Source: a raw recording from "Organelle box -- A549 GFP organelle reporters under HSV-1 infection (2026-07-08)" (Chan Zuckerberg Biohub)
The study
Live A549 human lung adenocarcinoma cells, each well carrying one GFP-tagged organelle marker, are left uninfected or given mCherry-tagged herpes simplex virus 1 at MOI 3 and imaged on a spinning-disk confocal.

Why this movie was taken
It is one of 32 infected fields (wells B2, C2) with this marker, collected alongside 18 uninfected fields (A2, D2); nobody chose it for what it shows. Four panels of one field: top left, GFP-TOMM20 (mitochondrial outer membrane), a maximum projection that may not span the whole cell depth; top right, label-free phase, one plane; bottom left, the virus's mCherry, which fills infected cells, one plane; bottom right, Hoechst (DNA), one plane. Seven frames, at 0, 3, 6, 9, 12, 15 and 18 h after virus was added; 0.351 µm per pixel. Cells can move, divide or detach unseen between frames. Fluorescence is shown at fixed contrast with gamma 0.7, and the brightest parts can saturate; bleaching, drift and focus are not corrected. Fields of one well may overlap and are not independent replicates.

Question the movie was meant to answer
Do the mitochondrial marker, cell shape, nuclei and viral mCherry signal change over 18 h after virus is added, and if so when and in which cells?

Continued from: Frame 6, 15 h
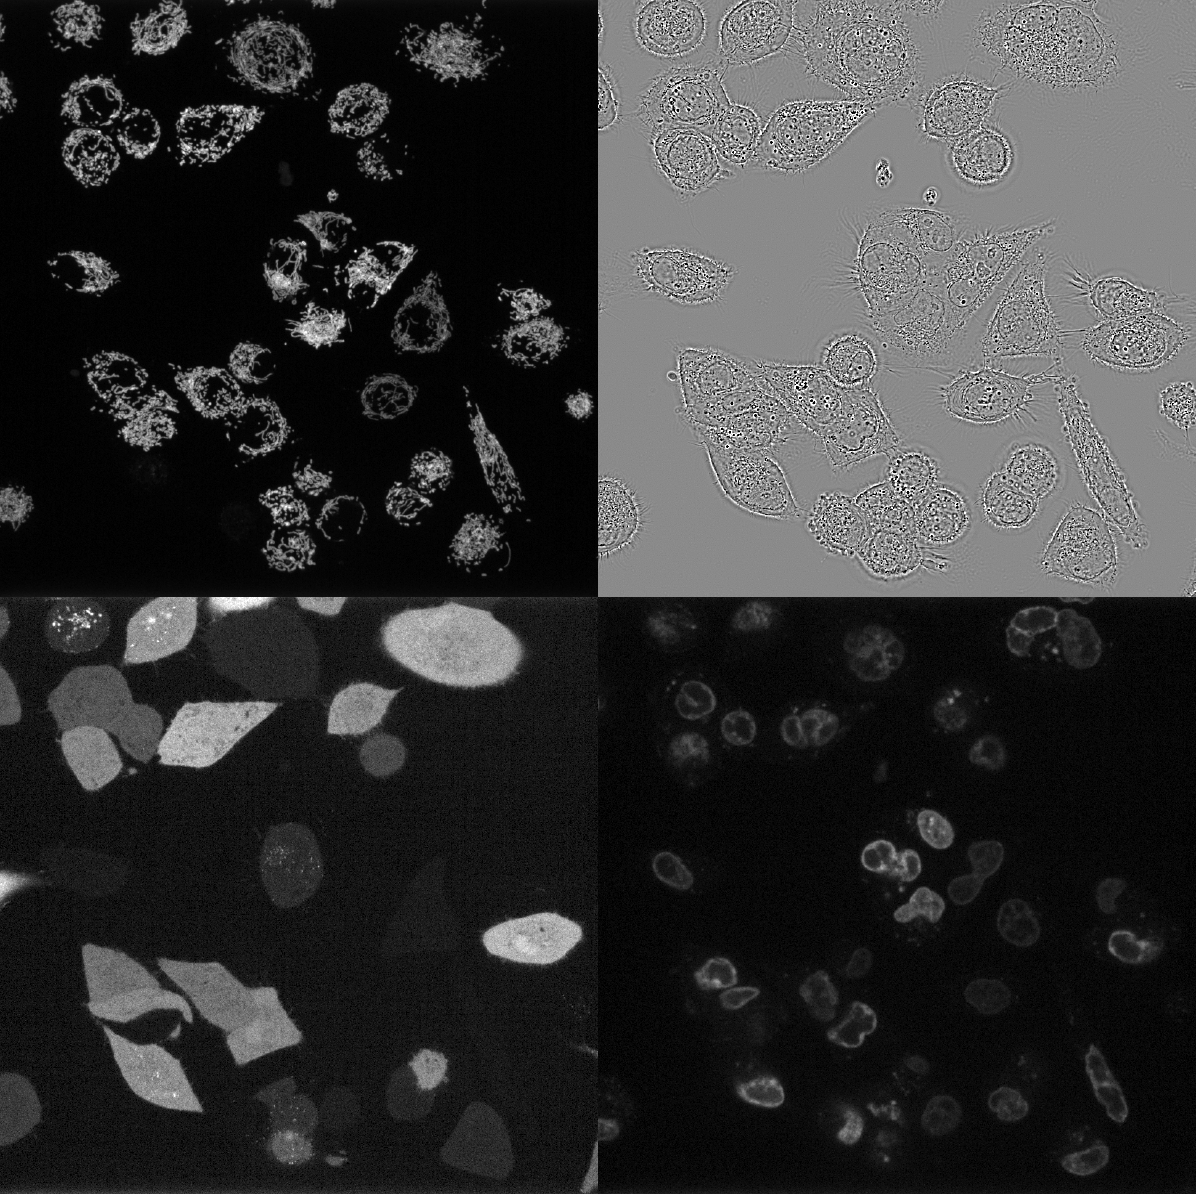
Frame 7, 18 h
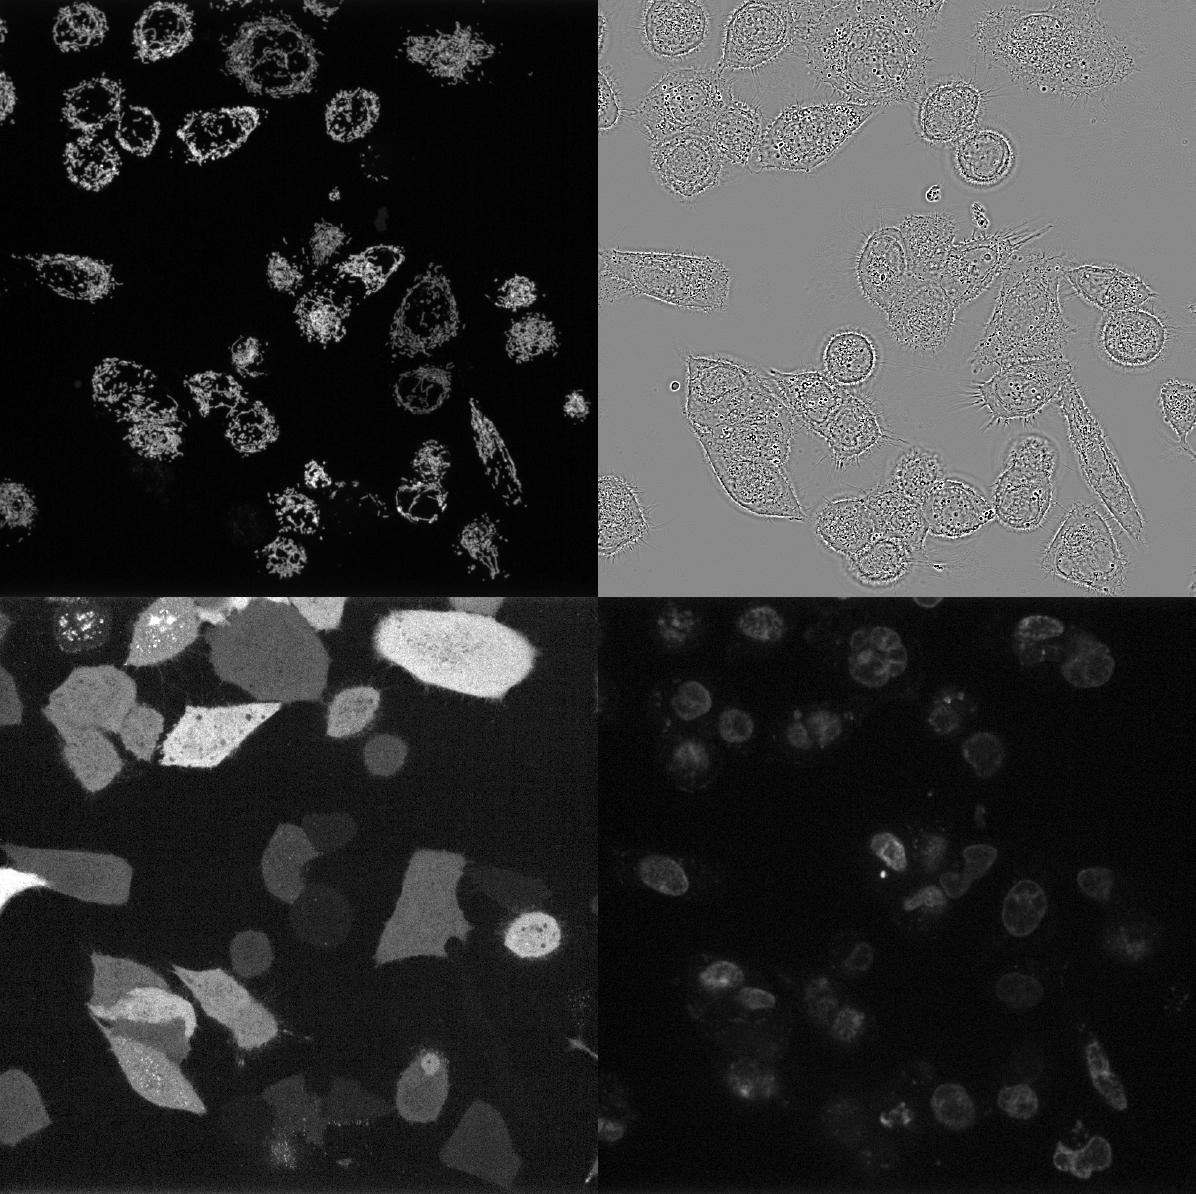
Viral gene expression is still appearing in late cells and building up in earlier ones. The isolated left-hand cell and the dim-TOMM20 cell that lit at 15 h brighten strongly, as does the large upper multinucleate cell. mCherry newly appears in further central-island cells and a rounded neighbour of the lower-left group. Slow first-round infection and secondary spread both remain possible; the spindle stays barely above background.

Two central cells that still held long mitochondrial filaments at 15 h now contain short pieces as faint mCherry appears. The two dim-TOMM20 neighbours make the same point: the lit one now has short pieces, while the dark one keeps long loops and a plain nucleus. This strengthens the link between infection and fragmentation. TOMM20 almost vanishes from a rounded upper cell that retains mCherry, perhaps because its mitochondria left the imaged depth.

Shape responses diverge: the right-hand expresser rounds up again, with mCherry-free holes that are perhaps vacuoles, while the left-hand and lit dim-TOMM20 cells elongate or spread. One lower-island cell loses much of its diffuse mCherry, through leakage or a plane shift.

Many Hoechst rims are now less distinct, so their clarity at 15 h was probably partly focus-dependent, although rims remain in several expressing cells.

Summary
HSV-1 delivers its genome to the nucleus, where viral genes switch on, and this population passed through that programme out of step. At 0 h the A549 cells were spread, with perinuclear crescents of mostly short TOMM20-labelled mitochondria. By 3–6 h many cells had contracted over retraction fibres and mitochondria had lengthened into looping tubules. Cells still divided; one multipolar mitosis at 3 h ended by 6 h in a multinucleate cell. Viral mCherry was barely detectable in at least three cells at 6 h, clear in about a dozen at 9 h, rose through 12–15 h, and reached central-island and other late cells by 18 h. Two upper cells apparently fused between 6 and 9 h and mixed their mitochondria by 12 h. From 12 h mitochondria increasingly became short pieces, probably because fission outpaced fusion. Rimmed nuclei were clearest at 15 h, consistent with replication compartments pushing chromatin outward, but less distinct at 18 h, so focus probably contributed. Shapes diverged: some cells rounded while others spread or elongated. Most cells remained attached.

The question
Largely answered at the level of fields. Viral expression clearly changes: absent at 3 h, a trace in a few cells at 6 h, clear at 9 h, brighter and more widespread to 18 h. Cells shrink: the area they cover fell from about 67% to 49% of the field, whereas in three uninfected fields it rose to 85–97%. Mitochondria elongate by 6 h, with free ends falling by about a fifth, in all three infected fields measured and in none of the uninfected ones, then shorten from 12 h to about the uninfected level or slightly beyond. Late-lighting central cells, and a dim-TOMM20 cell that lit beside one that stayed dark, tie shortening to infection, though some unlit cells held short mitochondria and some expressers kept tubules. Contraction does not track mCherry brightness. Emptied, rimmed nuclei at 15 h were not seen in uninfected fields, but focus varies. Early contraction and elongation therefore go with the infected wells, but a mock inoculum is needed to assign them to viral replication, and late recruitment cannot be assigned to cell-to-cell spread.

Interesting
1. Mitochondria elongated, and many cells contracted, before most cells showed any mCherry (3–6 h). Uninfected wells did neither, so recovery from handling is unlikely; early infection or a response to the inoculum remains. Elongation in HSV-1-infected cells is reported in some work (PMC9262197) and fragmentation in other (PMC8609356); here one follows the other. Compare UV-inactivated virus and mock inoculum, imaging more often.

2. The spindle cell showed only a trace of mCherry at 15–18 h, yet its nucleus was rimmed and its long mitochondria were breaking up by 15 h. Infection may run well ahead of a weak reporter, or the cell may be responding to neighbours or stress. Confidence is low, from one cell. Fix and stain for ICP4 and ICP8, matched to the live record.

3. Bright mCherry puncta accumulated in two adjacent upper cells by 12 h, one with a dim body and one with strong diffuse signal. They may be reporter held in lysosomes, since mCherry resists acid and proteolysis, or protein aggregates. Puncta are clear; their identity is a guess. Test with LAMP1 or LysoTracker, and by inhibiting autophagy.

4. Two neighbouring cells apparently became one between 6 and 9 h, sharing mCherry and later mitochondria. Viral glycoproteins could have fused them; the event itself fell between frames. Mix cells with two different labels and image every few minutes.

